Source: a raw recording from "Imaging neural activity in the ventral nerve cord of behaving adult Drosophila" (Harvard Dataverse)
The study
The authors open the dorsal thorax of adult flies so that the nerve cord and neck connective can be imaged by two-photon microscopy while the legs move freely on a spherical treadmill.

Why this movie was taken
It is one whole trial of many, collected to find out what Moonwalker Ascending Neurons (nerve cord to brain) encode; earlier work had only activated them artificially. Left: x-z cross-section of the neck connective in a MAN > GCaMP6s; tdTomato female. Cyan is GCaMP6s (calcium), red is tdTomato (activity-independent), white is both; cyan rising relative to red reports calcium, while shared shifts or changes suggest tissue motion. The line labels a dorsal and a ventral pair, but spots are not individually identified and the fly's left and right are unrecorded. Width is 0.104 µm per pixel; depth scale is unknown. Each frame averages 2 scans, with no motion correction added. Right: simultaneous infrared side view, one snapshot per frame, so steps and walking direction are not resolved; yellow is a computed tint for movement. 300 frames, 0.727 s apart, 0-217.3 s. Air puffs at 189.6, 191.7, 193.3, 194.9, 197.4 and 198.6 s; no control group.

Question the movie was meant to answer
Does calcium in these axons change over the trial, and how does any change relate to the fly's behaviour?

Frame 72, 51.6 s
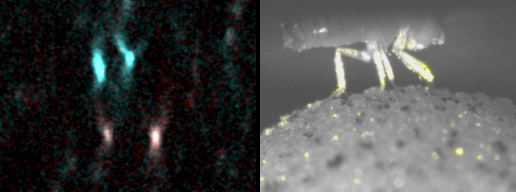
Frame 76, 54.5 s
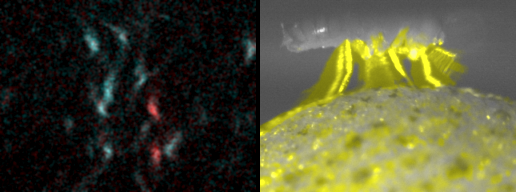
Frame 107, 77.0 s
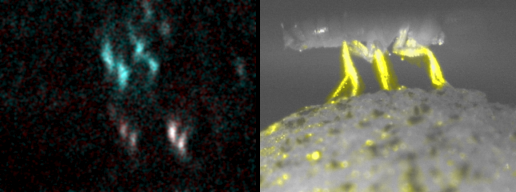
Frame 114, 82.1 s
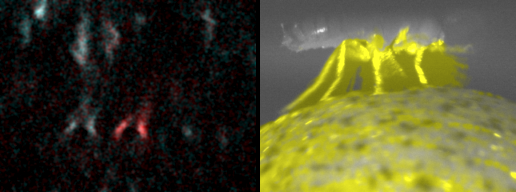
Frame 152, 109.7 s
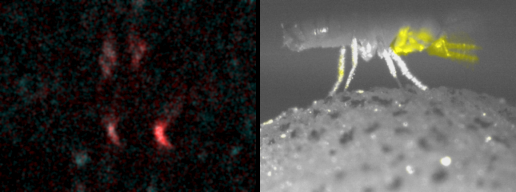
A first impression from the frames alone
The same elongated-pair calcium burst comes with V1, V2 or neither ventral-type axon, as if 'event' and 'side' were carried separately. Seen in frames: when the elongated pair is strongly GCaMP6s-rich, V2 is near balance at 51.6, 61.8-77.0 and 217.3 s and pale at 130.1 and 204.2 s. V2 is tdTomato-dominated while V1 is GCaMP6s-rich at 80.7, 161.3 and 167.2 s. V1 is low or intermediate and V2 is low at 98.8 and 149.0 s. Inference: the synchronous pair may report that an event or change of state happened, while the ventral-type pair adds which side or which posture, a combinatorial message to the brain. My recollection is that the source study described synchronous transient dorsal activity and more independent, sustained ventral activity. Independence would then be confirmation, but sorting dorsal bursts by their ventral partner would be an extra step. Chance overlap of slow ventral signals with frequent dorsal bursts is the main alternative.

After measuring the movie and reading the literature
Upper-axon calcium bursts favour one lower axon
In one trial of one fly, one of two lower nerve-cord axons rose with 10 of 15 calcium bursts in the synchronous upper pair while its partner did not rise more often than chance, which argues against a clean split into "event" and "side" messages.

Moonwalker ascending axons carry signals from the nerve cord to the brain. The first reader proposed that the paired dorsal burst says 'something happened' while two ventral axons say 'which side'. The decisive test, turning or posture against burst type, cannot be run here: direction and anatomical side are not recorded in the movie. Nor can the pattern be repeated: the three other movies come from one other fly without a usable ventral pair. Everything below is one trial of one fly.

I measured GCaMP relative to tdTomato in all four axons, fitting the double images that scan averaging creates; single-image rows give the same traces. The dorsal axons fire together (r=0.97), and ventral levels do differ between bursts. Of 111 high-dorsal frames, 26 are V1-high/V2-low, 9 the reverse and 17 both high. 'Neither' is not seen by level: 0 of 15 bursts. Display colour misled: V2 measures 0.47 both where called pale and where called tdTomato-dominated.

The signals are not cleanly separate. V2 rises at 10 of 15 bursts against 4.5 expected, V1 at 6 against 5.2. V2's coupling (r=0.51) exceeds every shifted trace, holds in each quarter and under nine burst definitions, and is larger than V1's (difference 0.26, interval 0.06-0.46). It survives detrending, ball-motion regression and flank subtraction.

V1 minus V2 in high-dorsal frames looks like time-shifted traces in mean (p=0.54) and spread (p=0.35). Against my reading, its mean at burst peaks is raised (p=0.011), and in most burst definitions; V1's level is also raised at peaks, and its weak correlation with dorsal excludes zero. Five of 15 bursts lack a V2 rise. So the clean event/side split is unsupported, but a mixed code is not excluded.

The most economical account, an inference, is synchronous dorsal events overlapping slower ventral signals, V2 sharing some input or behaviour with the dorsal pair. Whether that is a property of these neurons or this fly's behaviour that day is untested.

The source paper reports synchronous dorsal activity linked to six-legged pushing and focused on the dorsal pair; I found no ventral analysis in the passages read. Later work shows a left-right difference encoding turning in another ascending pair (PMC10076225), so a shared-plus-side signal would be a known kind. What is left as new is a modest, exploratory asymmetry, worth testing in flies with visible ventral axons and recorded ball velocities.

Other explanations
1. Combinatorial code, dorsal = event, ventral = side or posture (about 8%). For: V1-high/V2-low (26 of 111 high-dorsal frames) and V2-high/V1-low (9 of 111) both occur; mean V1-V2 is raised at peaks (p=0.011). Against: V2 is not independent of the event signal; spread of V1-V2 is like shifted traces; V1-V2 at bursts is unrelated to ball motion (Spearman 0.27, p=0.33, n=15; weak, as ball motion lacks direction). A side code with some shared drive (rather than a clean split) is not excluded.

2. A stable one-sided link: V2 specifically recruited with dMAN bursts (about 20%). For: 10 of 15 bursts; all four quarters; holds across burst definitions; survives detrending (0.54) and walk regression (0.42). Against: 5 of 15 bursts lack a V2 rise (V2 -0.09 at 101 s, 0.00 at the 193 s puff burst); bursts with a V2 rise had somewhat more ball motion (0.79 against 0.57, untested); one fly, one trial.

3. Dorsal light bleeding into ventral spots, or motion (about 5%). For: haze at a +24 px pseudo-axon follows dorsal (r=0.25-0.28). Against: its amplitude is 0.02 against 0.48 for V2; flank subtraction leaves V2-dorsal at 0.49-0.51; V1, beneath a dorsal axon, is less coupled.

4. Chance overlap of independent slow traces (about 2% for V2; still viable for much of V1). Against: checks.

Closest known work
Nearest: PMC6197219 (passages opened). Same line and dataset, same synchronous dMAN bursts, tied to pushing. Differs: no ventral analysis in the passages read.

PMC10076225 (passages opened): MANs encode pushing and backward walking, with weaker forward-walking encoding; in the SS51046 'turn AN' pair, roll velocity predicts the left-right activity difference while both axons are active in forward walking. Same: a shared signal plus a side difference in ascending axons. Differs: another line, one pair, ball direction measured; no dorsal-MAN to ventral-MAN comparison in the passages read.

Left as new: in one trial, unequal coupling of the two ventral axons to the dorsal pair.

PMC11446846, PMC7710706, PMC7605633: search results only, not opened.

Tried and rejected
Colour-based labels (inconsistent with ratios). Level-based 'neither' (0 of 15). Median-split classes: both 7, V1 only 4, V2 only 2, neither 2 against null 4.6/3.0/2.6/4.9; both ventral levels are raised at peaks (V1 1.13 against 0.90±0.07; V2 0.53 against 0.46±0.03), so level, unlike onset rise, links V1 to bursts too. V1-V2 against ball motion: p=0.33. Bleed test: insufficient to explain V2. Other fly's spots: too dim. Burst-definition sweep, block bootstrap, reversed-trace null and quarters: V2 result holds. Thresholds were mine, several tests were run without multiple-comparison correction, and the V2/V1 contrast was found after looking, so it is exploratory.

